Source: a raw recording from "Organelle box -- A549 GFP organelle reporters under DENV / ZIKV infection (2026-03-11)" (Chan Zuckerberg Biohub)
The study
Live A549 human lung adenocarcinoma cells, each well carrying one of six GFP-tagged organelle markers, were imaged in 3D on a spinning-disk confocal in two uninfected wells, a dengue-virus well and a Zika-virus well.

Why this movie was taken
It is one of 9 Zika fields (well D5) with this marker, in a collection that allows organelle reporters to be compared across infected and uninfected wells; it was not chosen for what it shows. Left panel: GFP-tagged EDC4, a P-body marker, as a maximum projection that may not span the whole cell depth, shown with gamma 0.7 and fixed contrast; the brightest parts can saturate. Right panel: label-free phase of the same field, one plane. Scale 0.353 µm per pixel. Only 4 frames, at 0, 6, 12 and 18 h after the first frame; filming began a few hours after virus was added, exact delay and dose not given. No channel reports which cells are infected. Cells can move, divide or detach unseen between frames. No correction for bleaching, drift or focus. Fields of one well may overlap.

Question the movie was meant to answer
Over 18 h in a Zika-virus-treated well, do the EDC4 signal and the number, shape and arrangement of the cells change, and if so how and when?

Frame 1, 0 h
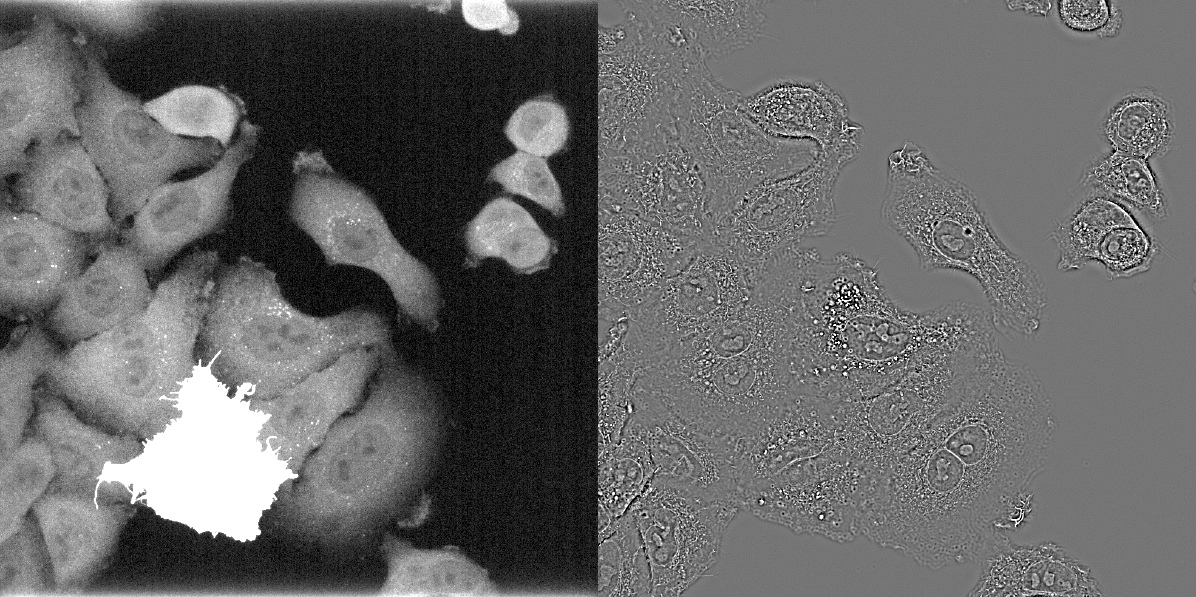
These A549 lung carcinoma cells carry GFP-tagged EDC4, a scaffold that recruits the decapping enzyme DCP2 and its regulators and links mRNA decapping to decay by XRN1 (PMC13103063). EDC4 is found both in a soluble cytoplasmic pool and in P-bodies, RNA–protein condensates that hold repressed transcripts and decay factors. Zika's capped RNA genome is translated and copied at ER membranes. In other flavivirus infections P-bodies were disrupted, and structures in the viral 3′ end stalled XRN1, leaving RNA fragments that inhibit it (PMC3939463), so the movie asks whether EDC4 redistributes and whether the cells survive.

At this point most cells look healthy: they are spread flat, with intact nuclei and clear nucleoli, in an epithelial patch with a free edge, while a few compact cells sit apart. EDC4 is mostly diffuse, with small puncta, probably P-bodies, in many cells. One cell at the patch edge has puncta clustered against its nucleus; most of them lie beside, not on, its phase-dense granules, so granule autofluorescence is an unlikely source. Expression varies widely; one cell bristling with thin protrusions saturates, probably from very high reporter expression, hiding any P-bodies. Compact cells look brighter partly because they are thicker.

No cell shows overt cytopathic damage, but infection cannot be assigned, and this frame is already hours after virus addition.

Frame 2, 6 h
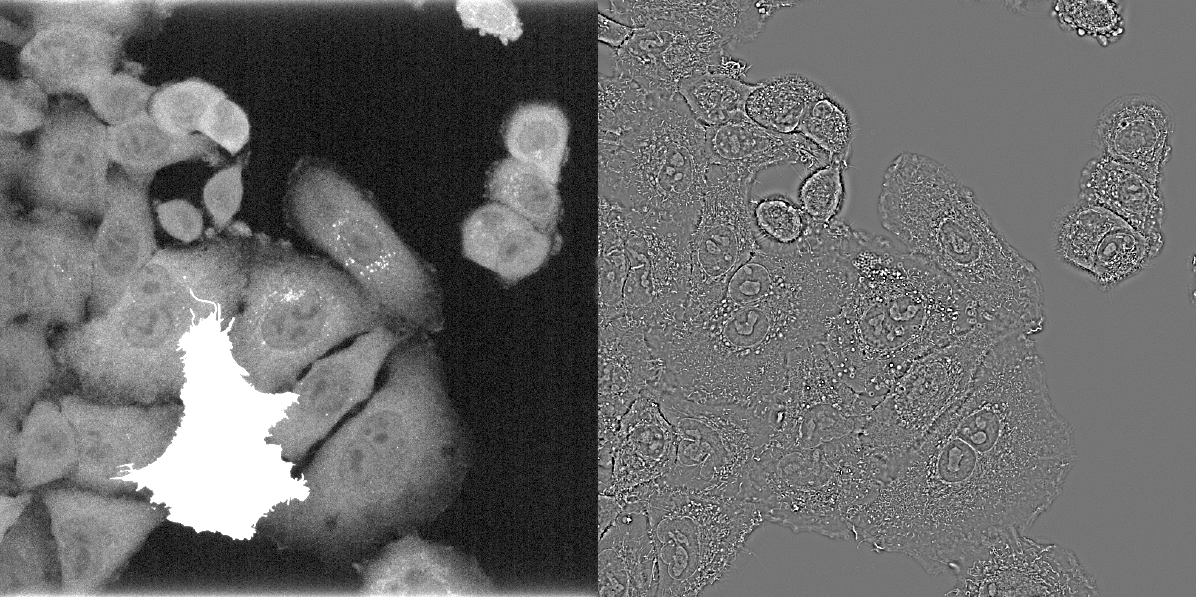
The EDC4 pool diverges between cells: scattered puncta fade in several patch cells, including the narrow cell beside the saturated one, whereas the elongated cell brightens the puncta it already had and spreads them round its nucleus. Its detectable puncta stay near 25, but the bright ones rise from about 8 to 18, so its condensates take up more EDC4 rather than multiply. The edge cell's cluster draws tight against its nucleus, between it and the remaining phase-dense granules rather than on them. Puncta loss would fit flavivirus-driven P-body disassembly, but it is not specific: detectable puncta also thin out over these six hours in uninfected fields of the same experiment, so cell-cycle or translation changes, bleaching or focus could explain it. The gain could be a stress response, with stalled mRNAs condensing with EDC4. Neither change identifies infected cells.

The epithelium is still motile: the elongated cell now meets the patch, closing most of the gap, and the saturated cell extends its body and thin protrusions over a neighbour. Two pairs of small cells at the upper edge are probably daughters of divisions, though migration is possible. One isolated cell is now covered in blebs, perhaps early death, and the middle cell of the detached cluster has turned granular with small blebs along its edges. Most cells remain spread with intact nuclei, so there is no widespread cytopathic effect.

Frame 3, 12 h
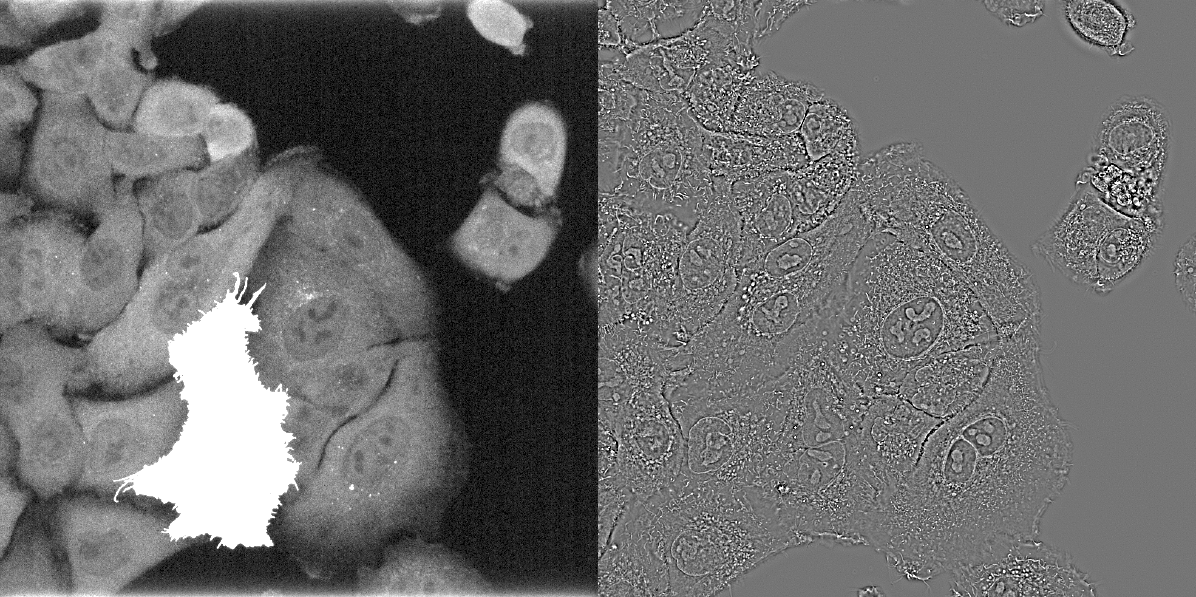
The elongated cell has lost most of its bright perinuclear puncta while joining the patch and spreading, so its EDC4 condensation was transient. Bright puncta fall from about 18 to 4 while its diffuse EDC4 drops only about a tenth, which argues against bleaching alone. Probably its P-bodies dissolved as stress eased or mRNA repression fell; viral disassembly or a focal shift remains possible. The edge cell's cluster weakens by about a quarter but stays against the nucleus although its phase-dense granules are no longer conspicuous, which further separates the cluster from those granules. The large binucleate cell at the free edge instead shows a few bright puncta, so loss is not universal.

Cells keep dividing and closing the patch. Two cells now fill the place of the narrow cell, each with its own nucleus and a sharp border between them, so it has probably divided. P-bodies disassemble before mitosis in other human cells (PMC3534667), so a normal cycle could explain its earlier loss of puncta. The two compact cells in the upper gap have flattened against their neighbours, consistent with daughters respreading, and their signal falls by about a quarter, as thinning would predict. In the detached cluster, the middle cell, already granular and blebbed, has become shrunken, coarsely granular and dimmer, probably dying, from infection or ordinary turnover. The isolated blebbing cell is now smoother and elongated and keeps its EDC4 signal, so my early-death reading looks wrong. Overt damage remains confined to single cells.

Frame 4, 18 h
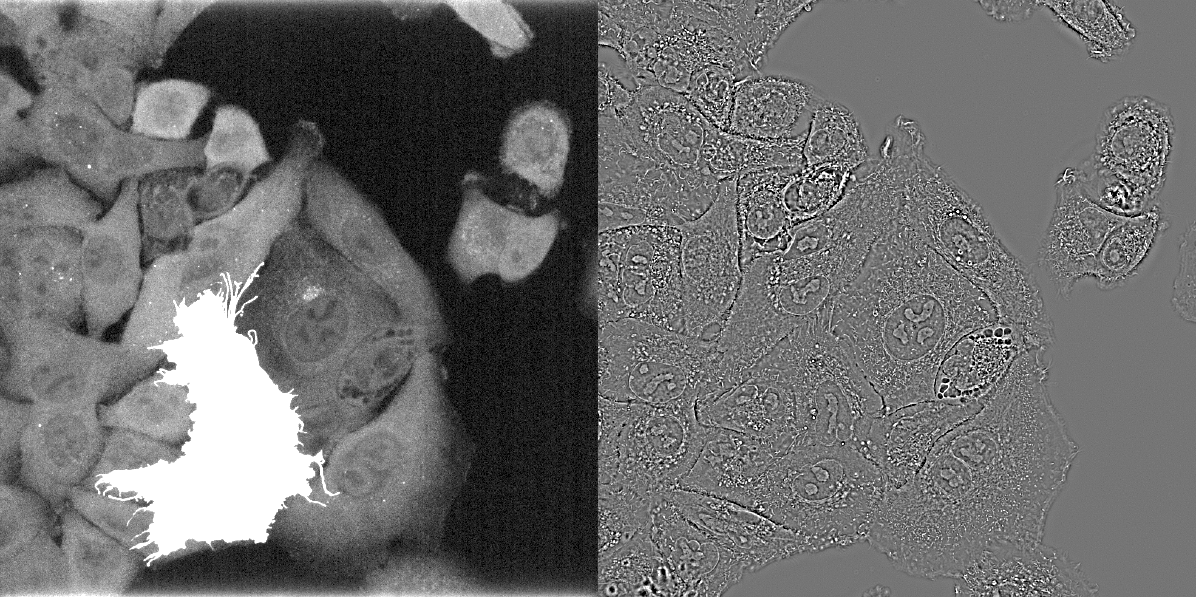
Damage now appears inside the patch, and in recently formed cells. A small cell at the free edge, one of the two that replaced the narrow cell, has filled with round vacuoles a few micrometres wide that exclude EDC4, leaving dark holes in the diffuse pool. The two cells that had respread in the upper gap have dimmed again, with EDC4-poor pockets around their nuclei, and one has a thick, refractile outline. In the detached cluster, the shrunken middle cell has lost most of its remaining EDC4, as expected if its membrane has failed, and the cell above it has turned coarser and dimmer. In other work, Zika caused ER-derived cytoplasmic vacuolation and paraptosis-like death (PMC6971992), so infection is a candidate, but swollen endolysosomes or ordinary degeneration could look similar, and most neighbours stay spread with intact nuclei.

EDC4 puncta still vary by cell. A binucleate cell deeper in the patch regains bright puncta beside its nuclei, while the binucleate cell at the free edge loses most of its own. The edge cell's cluster tightens and stands out more, largely because its diffuse pool has dimmed by about a fifth or more, not because the cluster's peak is brighter. Condensation thus fluctuates; detectable puncta across the field stay near their 12 h level.

The patch is still proliferating: two cells beside the saturated cell have each been replaced by a smaller pair, probably daughters. The saturated cell survives, spreading further with longer protrusions. Without an infection marker, none of this can be assigned to Zika.

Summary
EDC4 links mRNA decapping to decay and is found both in a soluble pool and in P-body condensates, so its puncta partly report how much mRNA is held repressed. At 0 h most A549 cells are spread and intact, with diffuse EDC4 and scattered puncta. By 6 h puncta fade in several patch cells, but those round the elongated cell's nucleus brighten. By 12 h that cell has lost most of them, keeps its diffuse EDC4 and has joined the patch, while the binucleate cell at the free edge shows a few bright puncta that are mostly gone by 18 h. The edge cell keeps a juxtanuclear cluster throughout, weaker at 12 h and tighter at 18 h, as its diffuse pool dims.

Meanwhile the epithelium closes its gaps and cells probably divide in every interval. One detached cell is granular and blebbed at 6 h, shrunken at 12 h and almost without EDC4 at 18 h. At 18 h a patch cell is vacuolated, and two small cells that had respread by 12 h are dim with EDC4-poor pockets.

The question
The movie answers this partly. Detectable puncta per cell area fall by about a third to 40% by 12 h and then hold, but single cells gain or lose them at different times. Puncta fall at least as much (about 45–70% over 18 h) in three uninfected fields of the same experiment, so the decline is not evidence of viral P-body disassembly; bleaching, crowding or focus could contribute. Cell arrangement changes from 6 h as gaps close and small cells appear; movement across the field edges prevents a reliable net count. Overt damage appears in one detached cell at 12 h and in the patch at 18 h. Cells with similar EDC4-excluding vacuoles or pockets appear at 18 h in two other Zika fields of this well but were not seen at 18 h in the three uninfected fields. That makes late vacuolation the better candidate for a viral effect, but fields may overlap, the sample is small, infected cells are unmarked, and six-hour gaps hide intermediate steps.

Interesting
1. The edge cell's diffuse EDC4 dims over 18 h, yet its juxtanuclear cluster persists after the phase-dense granules are no longer conspicuous. EDC4 might be retained near the centrosome or in a vesicular compartment, or the cell may simply be thinner. Confidence is low. Stain for DCP1A, LAMP1 and pericentrin, and normalise to a volume dye.

2. The damaged patch cells at 18 h are all small cells that probably arose by division during the movie: one of the two that replaced the narrow cell by 12 h, and the pair seen at 6 h. Division might expose latent damage, or newly divided cells may be more fragile; three cells cannot decide. Vacuoles excluding EDC4 are clear; whether they are swollen ER or endolysosomes is not. Test with ER and LAMP1 markers, Zika envelope staining and frequent imaging to follow lineages.

3. The saturated cell survives all 18 h with long protrusions overlapping neighbours, and its saturated area grows from about 2,200 to 3,500 µm². It may be spreading, or rising expression may push its thin margins into saturation. Very high EDC4 expression might alter adhesion, or brightness may merely reveal protrusions that are too dim to see elsewhere. The protrusions are certain, a causal link very uncertain. Image at lower exposure with a membrane dye, and compare sorted EDC4-high and EDC4-low cells with GFP-only controls.

